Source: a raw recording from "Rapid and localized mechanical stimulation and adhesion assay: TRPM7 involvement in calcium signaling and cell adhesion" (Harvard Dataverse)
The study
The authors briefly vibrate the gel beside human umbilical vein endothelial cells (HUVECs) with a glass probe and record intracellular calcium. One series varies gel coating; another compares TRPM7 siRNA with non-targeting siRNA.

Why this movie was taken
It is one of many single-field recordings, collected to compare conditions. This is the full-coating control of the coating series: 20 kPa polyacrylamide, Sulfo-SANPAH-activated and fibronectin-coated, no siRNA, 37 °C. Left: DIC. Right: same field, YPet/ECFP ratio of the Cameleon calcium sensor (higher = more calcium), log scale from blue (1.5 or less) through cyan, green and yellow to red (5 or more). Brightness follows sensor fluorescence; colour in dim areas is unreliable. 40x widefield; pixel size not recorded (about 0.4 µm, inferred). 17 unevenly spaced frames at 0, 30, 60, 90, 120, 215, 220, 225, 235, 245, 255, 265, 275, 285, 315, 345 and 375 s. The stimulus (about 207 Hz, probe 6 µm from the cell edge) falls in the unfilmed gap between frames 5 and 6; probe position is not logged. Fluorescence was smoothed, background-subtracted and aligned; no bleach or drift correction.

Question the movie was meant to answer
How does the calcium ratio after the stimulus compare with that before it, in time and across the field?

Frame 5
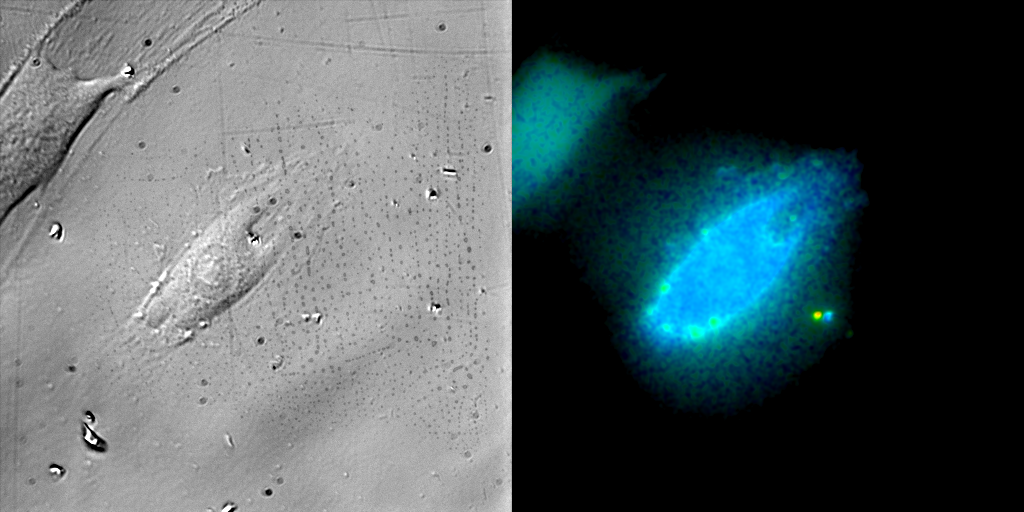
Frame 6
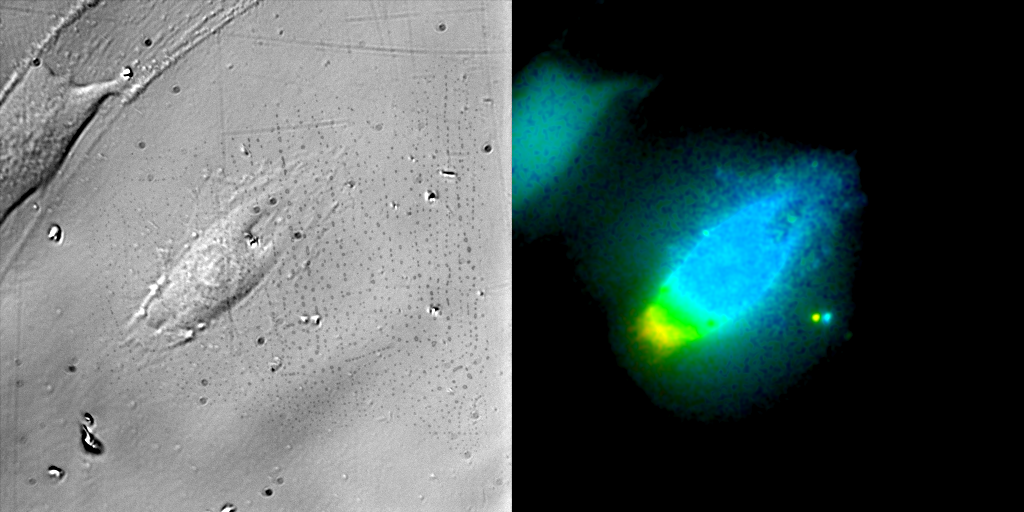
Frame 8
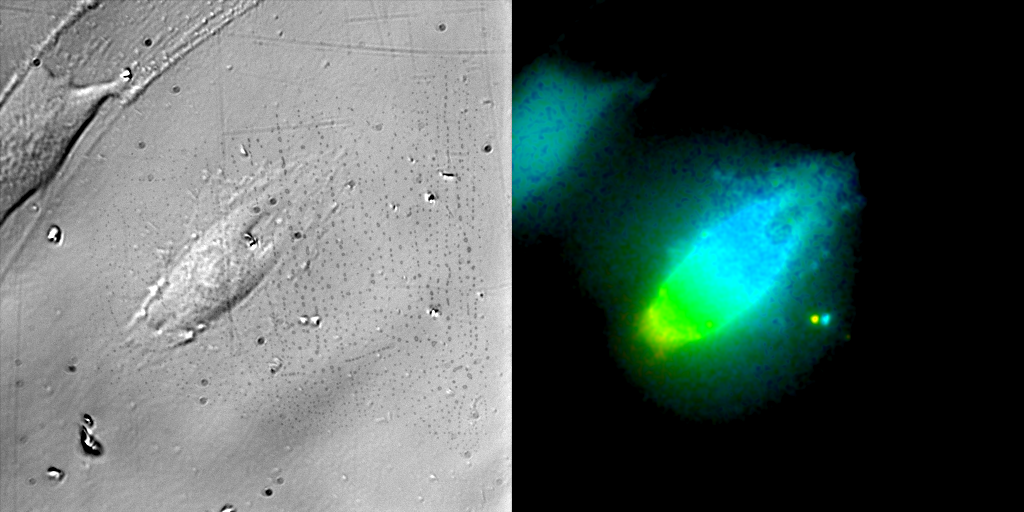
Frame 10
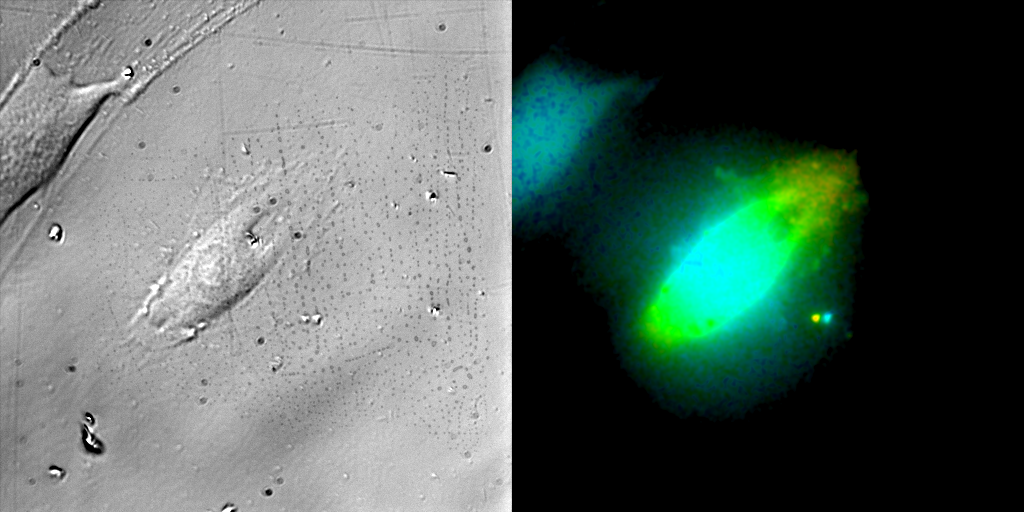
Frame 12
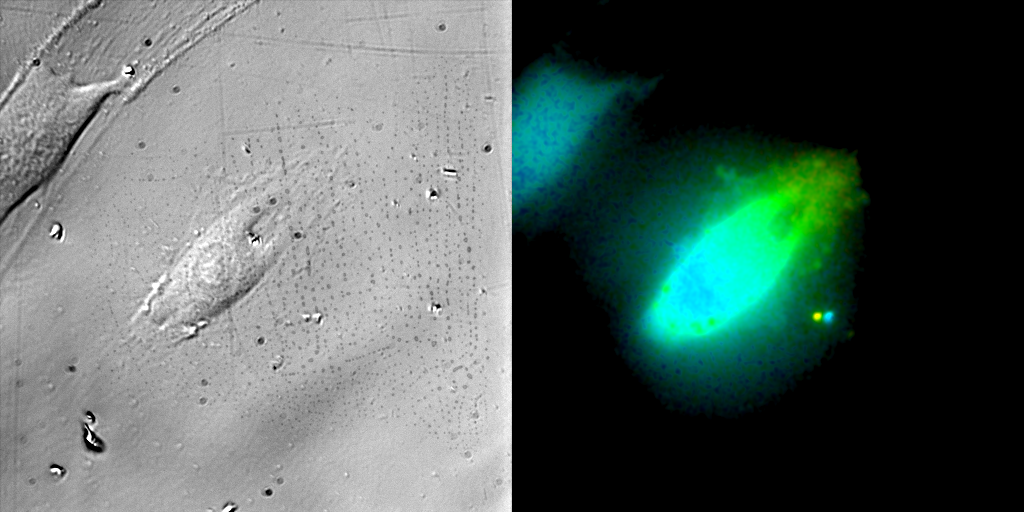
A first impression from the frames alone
The two ends of one cell signal largely in turn, with the middle quiet at the hand-over. Frames show the granule-bearing end high in frames 6-8. In frame 8 the tapered end begins to lift beyond quieter cytoplasm. In frame 9 the tapered end is high while the first end has mostly fallen and the middle is near rest. Both ends are raised in frame 10, and the tapered end dominates in frames 11-12. Diffusion from the first end should pass through the middle, so it does not explain the second source. Inference: either the ends hold independent excitable stores or channel clusters, or a messenger such as IP3, membrane voltage or released ATP reached the far end without raising calcium on the way. A fast wave between frames remains possible. The background predicts a response near the probe, not a delayed hand-over to the opposite pole.

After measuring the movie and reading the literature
Second calcium burst at a cell's far end
After the gel beside it was vibrated, one human vein cell showed high calcium at one end and then, about 10 to 20 seconds later, at the opposite end while its middle stayed almost at rest, and that second end had already flickered weakly before the stimulus.

The decisive tests cannot be run here: there is no unstimulated recording, no drug or calcium-free movie, and no probe position. What follows is one cell, with 0 of 5 other movies showing the same.

A cell vibrated from one side might be expected to raise calcium there and lose the signal with distance. In this HUVEC the granule-bearing end is high when imaging resumes and highest at 220 s. The opposite, tapered end is near baseline until 220 s; by 235 s it is up by 1.42 in ratio while the middle is up by only 0.095. The flanks are quiet too. Smoothing or drift cannot produce two peaks 200 px apart with a minimum between, and the neighbouring cell is flat. The observation is real.

Three measurements weaken the first reader's story. The tapered end rose alone by 0.13 at 60 s, before the stimulus, in the area that later burst (map correlation 0.83). The small lift at 225 s is no larger than that flicker, so the burst began somewhere between 220 and 235 s. And the ends do not simply alternate: the granule end fires again at 245 s while the taper is high, and the middle reaches 0.76 at 255 s as the tapered signal spreads inward.

Diffusion cannot make a far peak beyond a low middle. A simple full-size wave from the first end failed in all 660 simulated settings, but a weak or thin wave remains possible. I favour a separate excitable site at the tapered end. That the stimulus promoted it is inferred: strong end events were absent from 60 baseline end-frames in six movies, and the single weak one was this very end. A late burst at one visible end in another cell keeps coincidence a serious rival. Retraction of the granule end was already under way before the stimulus and does not decide the matter.

The absence elsewhere is weak evidence. Three other cells responded at one end only, but two of them run off the panel, leaving one clean counter-example.

The source paper measured a 50-pixel circle near the probe, reported weaker responses farther away and noticed no flickers. The nearest paper, the same laboratory's 2011 study, reports that far-end rises are common and depend on PLC, stores and contractility; its figures were not seen. What is left is the order of events and the prior activity of the second end. Local end-restricted pulses and waves that die near their origin are established. This is a clear new example of a known kind, with cause and mechanism untested.

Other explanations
1) Coincident spontaneous burst at an active end, unrelated to the stimulus: about 28%. For: baseline event at the same place, late burst at one visible end in another cell. Against: far larger and longer than the baseline event; 0 of 60 baseline end-frames had a strong one.
2) Fast calcium wave through the middle, missed between frames: about 12%. A simple full-size wave at constant speed from the granule end was simulated at the real frame times: 0 of 660 settings fitted taper timing and a low middle together; those few (5) fitting the taper left at least 0.69 in the middle, against 0.095 or less seen. The grid is coarse and assumes a mid-body height near 1 and decay of 2-10 s. A low or thin cortical wave is not excluded: with 5 s decay a wave just after 225 s could have reached about 0.7. Measured decays are 5.0-14.1 s.
3) Calcium diffusion from the first end: under 2%, because the far peak lies beyond a minimum.
4) Focus, drift, bleaching or display artefact: under 3%.
5) The probe stimulated both ends: about 1%; the taper was near baseline at 215-220 s.

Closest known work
Nearest: PMC3203865 (opened; same laboratory, 2011): HUVECs, Cameleon, sideways gel vibration. Same: 80% global responses, defined as a far third reaching at least half the near third; rises more than 50 um from the probe, where strain was minimal; near, middle and far time courses; global responses reduced by PLC, store and myosin inhibitors. What is left as new: the order (far burst over a low middle, within 20 s of the first imaged peak) and weak earlier activity at that end, in one cell. Its Figure 2 was not seen and could show a similar order.
PMC4422584 (opened): source; near-probe response only.
PMC4337650 (opened): laser-tweezer force transmitted deep into stem cells releases ER calcium. Same idea of remote release; passages read show no pole-to-pole timing.
PMC4421034 (opened): review of local calcium pulses and flickers at the front of migrating cells and influx aiding rear retraction. Same: end-restricted events. Different: no evoked hand-over.
PMC4300085 (opened): model of abortive versus propagating IP3-receptor waves. Same: waves that die near their origin. Different: model, no two-pole case in the passages read.
PMC10706333 (opened in part): endothelial calcium review; nothing matching in the passages found.
From memory only, not tested: endothelial waves starting at caveolin-rich edges (Isshiki and colleagues); not returned by search.

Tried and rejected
Diffusion along the axis (rejected). Passage along the flanks (quiet at 225-235 s). Full-size hidden wave (0 of 660 settings); a weak or thin wave is not rejected. Retraction as the trigger: dropped, since it was already under way before the stimulus; the taper's DIC patch is pinned by fixed dirt and uninformative, and the first attempt failed on a library argument. The 225 s lift as proof that the burst had begun: dropped, since it equals the pre-stimulus flicker. The highest tapered-end pixel in frame 8 lies at the mask edge and was not used. Raw-channel check impossible. Searches for two initiation sites or remote delayed responses in one endothelial cell gave no direct match.

